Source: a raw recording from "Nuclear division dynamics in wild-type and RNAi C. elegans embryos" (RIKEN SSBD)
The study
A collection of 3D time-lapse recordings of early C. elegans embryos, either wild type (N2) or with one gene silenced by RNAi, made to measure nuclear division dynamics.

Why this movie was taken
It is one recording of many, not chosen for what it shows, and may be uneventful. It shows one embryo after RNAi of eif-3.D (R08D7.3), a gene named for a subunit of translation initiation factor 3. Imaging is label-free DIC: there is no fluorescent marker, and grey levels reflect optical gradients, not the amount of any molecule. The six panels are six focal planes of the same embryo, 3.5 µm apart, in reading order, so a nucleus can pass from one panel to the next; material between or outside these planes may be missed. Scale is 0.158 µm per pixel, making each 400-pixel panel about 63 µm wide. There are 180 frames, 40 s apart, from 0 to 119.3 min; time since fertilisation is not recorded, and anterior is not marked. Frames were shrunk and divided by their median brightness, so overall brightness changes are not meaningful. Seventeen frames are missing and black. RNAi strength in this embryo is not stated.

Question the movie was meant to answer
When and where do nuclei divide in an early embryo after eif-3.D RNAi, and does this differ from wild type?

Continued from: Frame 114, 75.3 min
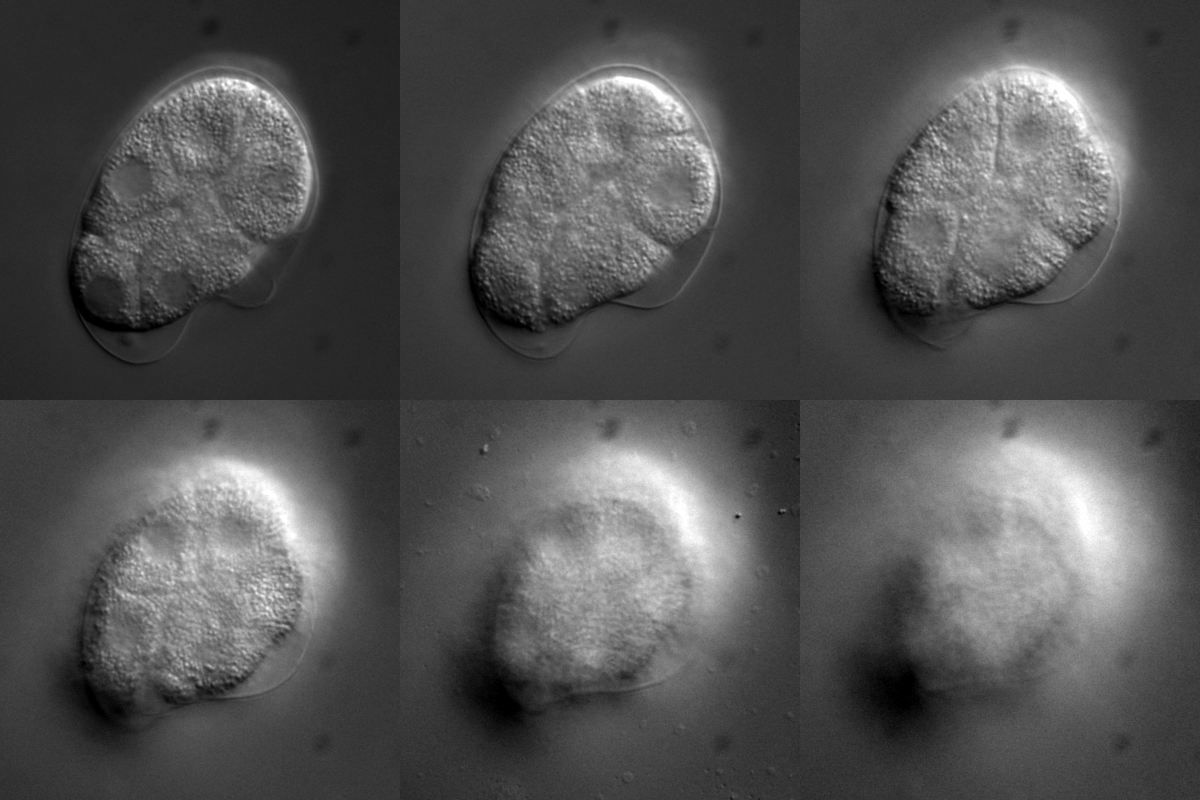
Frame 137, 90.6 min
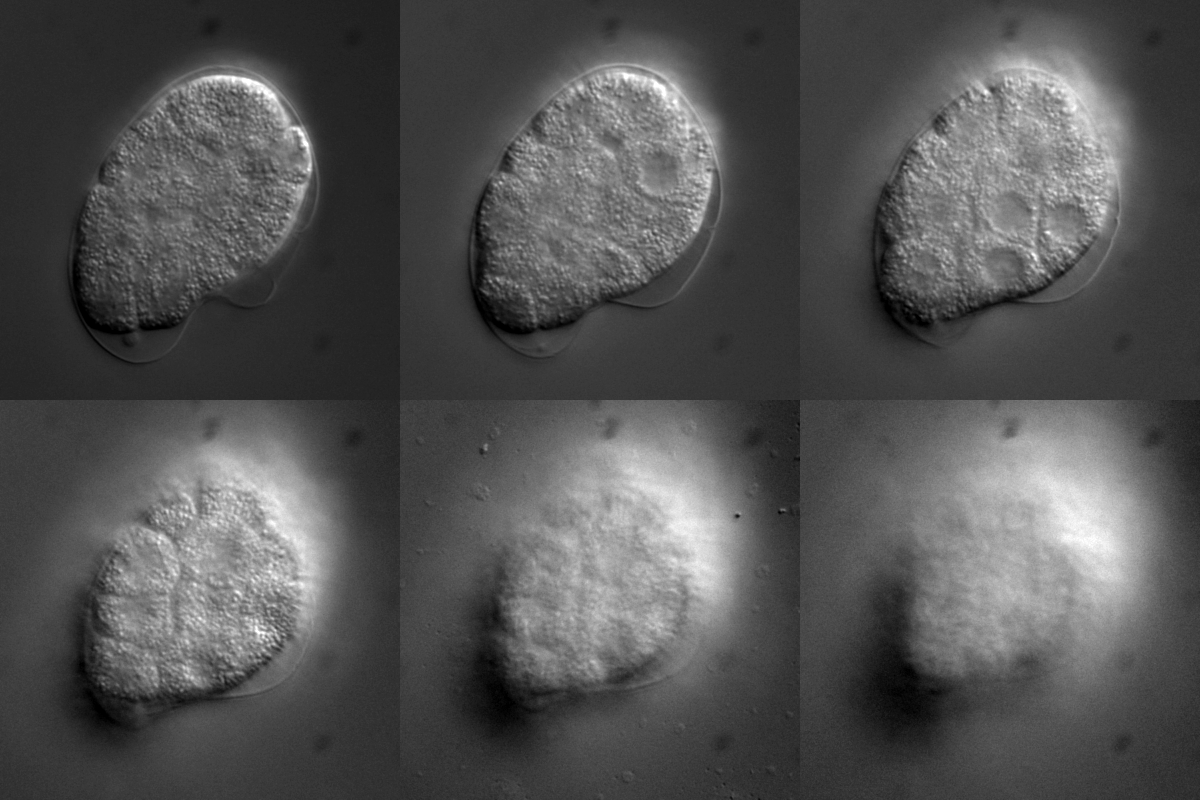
The endomesoderm cells now divide, with MS leading E, and the AB lineage is probably starting its next mitosis. From about 76.7 min clefts cut in beside E, and by 78.0 min they set off a small rounded lobe on MS's flank facing the bulge. This is probably MS cytokinesis, fitting the vague nucleus at 75.3 min, although loosening of the MS–E contact could contribute. E's nucleus fades at about 76.7 min; E then creases inward from its free surface at 80.6 min, and a boundary crosses it by 82.6 min. The clefts close as the cells re-adhere. By 90.6 min, clear-edged nuclei about 7 µm wide occupy this region, probably in MS and E daughters.

The AB-derived flank cell keeps a crisp nucleus at 85.3 min, but by 87.3–88.0 min its outline softens and only a vague clear zone remains, fitting envelope breakdown. The lobe-end nuclei follow and are indistinct by 90.6 min. Deep clefts now separate rounded cells on the deeper flank, suggesting mitotic rounding or cytokinesis. That is roughly 22 minutes after the previous AB breakdowns, a lengthening from 18–19 that also occurs in wild type. I cannot count every cell or place C and P3.

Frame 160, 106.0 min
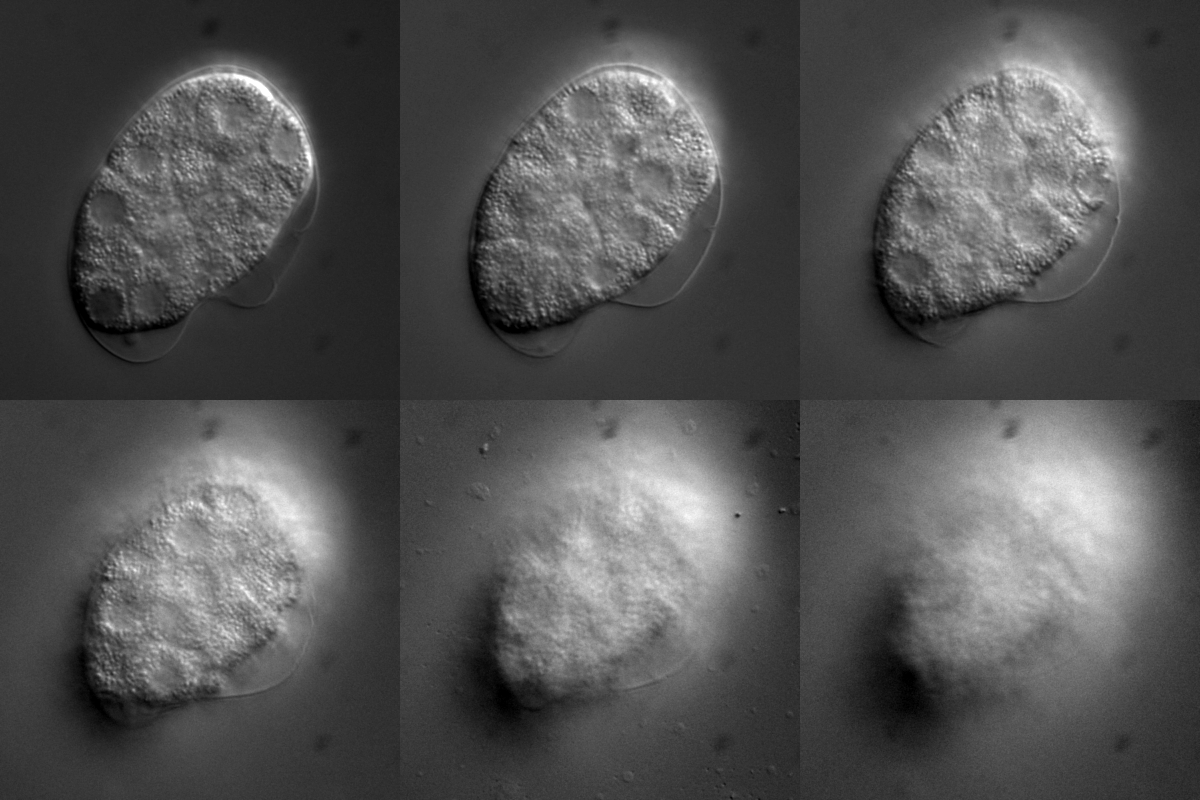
The embryo has finished another AB round and now looks mostly interphase, with more, smaller nuclei. At the lobe end, where nuclei were indistinct at 90.6 min, sharp outlines return by 93.3–96.0 min, fitting envelope reassembly after AB mitosis. By 106.0 min, clear zones roughly 5–7 µm wide occupy several planes, about six in the uppermost one alone. Cleavage without growth partitions a fixed cytoplasm, which probably limits nuclear size. Some nuclei may simply have risen into view, so I cannot count cells.

Two nuclei beside the bulge, probably those of the MS daughters, stay crisp to 96.0 min, soften at 98.6–100.6 min and are gone by 103.3 min. They have probably entered mitosis, about 20–25 minutes after MS cytokinesis. A neighbouring nucleus, perhaps an E daughter's, keeps its outline, fitting the longer E cycle of wild type.

Deep clefts largely close as cells re-adhere. Ea and Ep ingression, the start of wild-type gastrulation, is not resolvable here.

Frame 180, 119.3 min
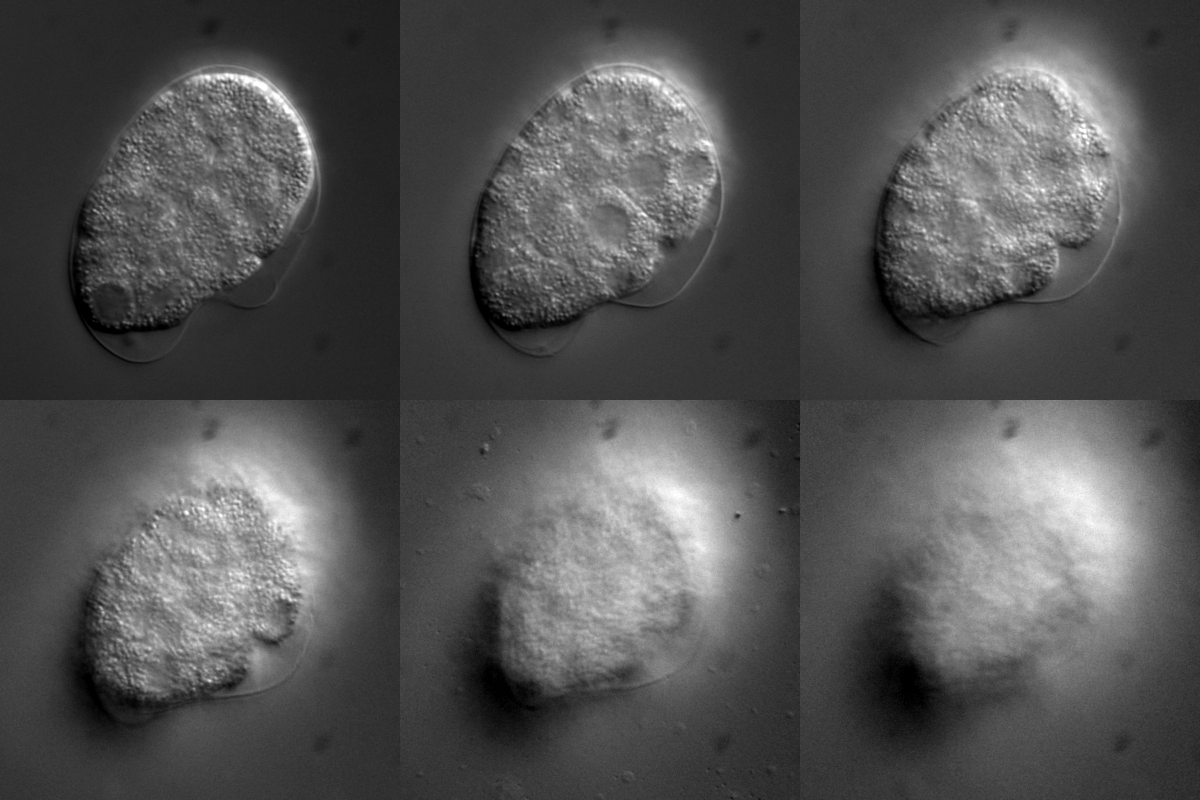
The AB lineage is probably entering another mitosis at the end of the recording. Most nuclei in the upper planes stay clear-edged to about 114.6 min, then lose their outlines by 117.3–119.3 min, fitting envelope breakdown. That is roughly 27–30 minutes after the previous AB round, so the cycle is lengthening, as it does in wild type. One lobe-end nucleus persists after its neighbour fades, so entry is not perfectly synchronous. A large nucleus at the posterior end of the uppermost plane goes earlier, fading between about 107 and 111 min without reappearing next to that plane. It probably belongs to another lineage, perhaps C, but I cannot trace it.

Beside the bulge, a nucleus about 6–7 µm wide stays crisp throughout, and another near the posterior end also persists. If these are E daughters, they are still in interphase nearly 39 minutes after E's furrow, which fits their 40–42 minute cycle in wild type, against 22–24 for MS daughters [PMC4152275]. From 112.6 min a cleft opens on the bulge-facing flank and deepens, leaving rounded cells on either side. MS-lineage cytokinesis or mitotic rounding could cause this. It might also accompany E-cell ingression, but the presumed E nucleus does not clearly move inward.

Across this movie, divisions continue in a broadly wild-type order despite the RNAi, whose strength remains unknown.

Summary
This early C. elegans embryo divides on maternal supplies without growing. Dynein and microtubules probably bring its pronuclei together, while actomyosin shapes the cortex and closes the furrows. A pseudocleavage furrow deepened until about 7 min and relaxed as the pronuclei met (9.3 min). They centred and began rotating (12.0 min), then lost their outlines at about 13–14 min. Cytokinesis (17.3–20.0 min) left a larger AB and a smaller P1. AB's nucleus broke down at about 30.7 min and P1's two to three minutes later, giving four cells. The AB daughters entered mitosis at 47.3–48.0 min, EMS by about 52 min and P2 by about 57 min. AB descendants divided again at about 66–73 min, MS from about 75 min and E from about 77 to 83 min. Further AB rounds began at about 87–90 min and, probably, 117–119 min. Nuclei shrank from about 10 to 5–7 µm as cleavage partitioned the cytoplasm. Identities are inferred from position and timing.

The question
The movie answers this partly. It shows when and where nuclei divide up to about eight cells: first mitosis centrally (about 13–18 min), then AB before P1 (30–37 min), and AB daughters before EMS before P2 (47–62 min). Set against one wild-type embryo from the same dataset, breakdown to first furrow took about 4 min in both, and AB furrowed 2 min before P1 in both. The first furrow to AB's furrow took about 16.7 min here and 15.3 min in wild type, a small difference that temperature or embryo variation could explain. AB breakdowns came about 17, 18–19 and 22 minutes apart, then about 27–30, a lengthening also known in wild type. I saw no change in order and no gross delay, but RNAi strength and temperature are unknown. One embryo dividing near-normally cannot show that eif-3.D is dispensable. After 62 min, many nuclei cannot be counted or assigned.

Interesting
The embryo occupies a loose, lobed envelope throughout and is broader than usual: about 43 by 33 µm once rounded, a length-to-width ratio near 1.3, against about 1.5 in two siblings from the same RNAi and in wild type. The shape is certain, but because the siblings look ordinary the RNAi is not a consistent cause; a single soft shell or mounting damage would do. Score more siblings and controls in utero, with eggshell markers and permeability dyes.

Despite that shape, P1 ended up alongside AB and the four cells formed rhombus-like contacts (34.0–42.7 min), as in wild type. In other work this diamond arrangement tolerates considerable eggshell deformation, through a balance of cell–cell attraction and repulsion [PMC5769634]. I am fairly sure of the contacts; that the same mechanism acts here is a guess. Test it by molding eif-3.D RNAi and wild-type embryos to the same shape.

The pseudocleavage furrow cut almost across the zygote (6.0–7.3 min), then fully reversed. Both RNAi siblings also furrowed deeply, while the one wild-type embryo I could compare indented less. This could mean stronger or longer cortical contraction after eif-3.D RNAi, but wild-type depth varies and the sample is tiny. Measure furrow depth and myosin in many embryos of each kind.

Clefts opened around divisions and later closed repeatedly (36.7–41.3, 52.7–62.0, 76.7–90.6 min), suggesting that mitotic tension transiently overcomes adhesion. Wild type shows such clefts too. The last one (112.6–119.3 min) stayed open and might instead reflect gastrulation. The cycling is fairly clear, the mechanism a guess. Film myosin, cadherin and an E-lineage marker together, and measure contact angles.

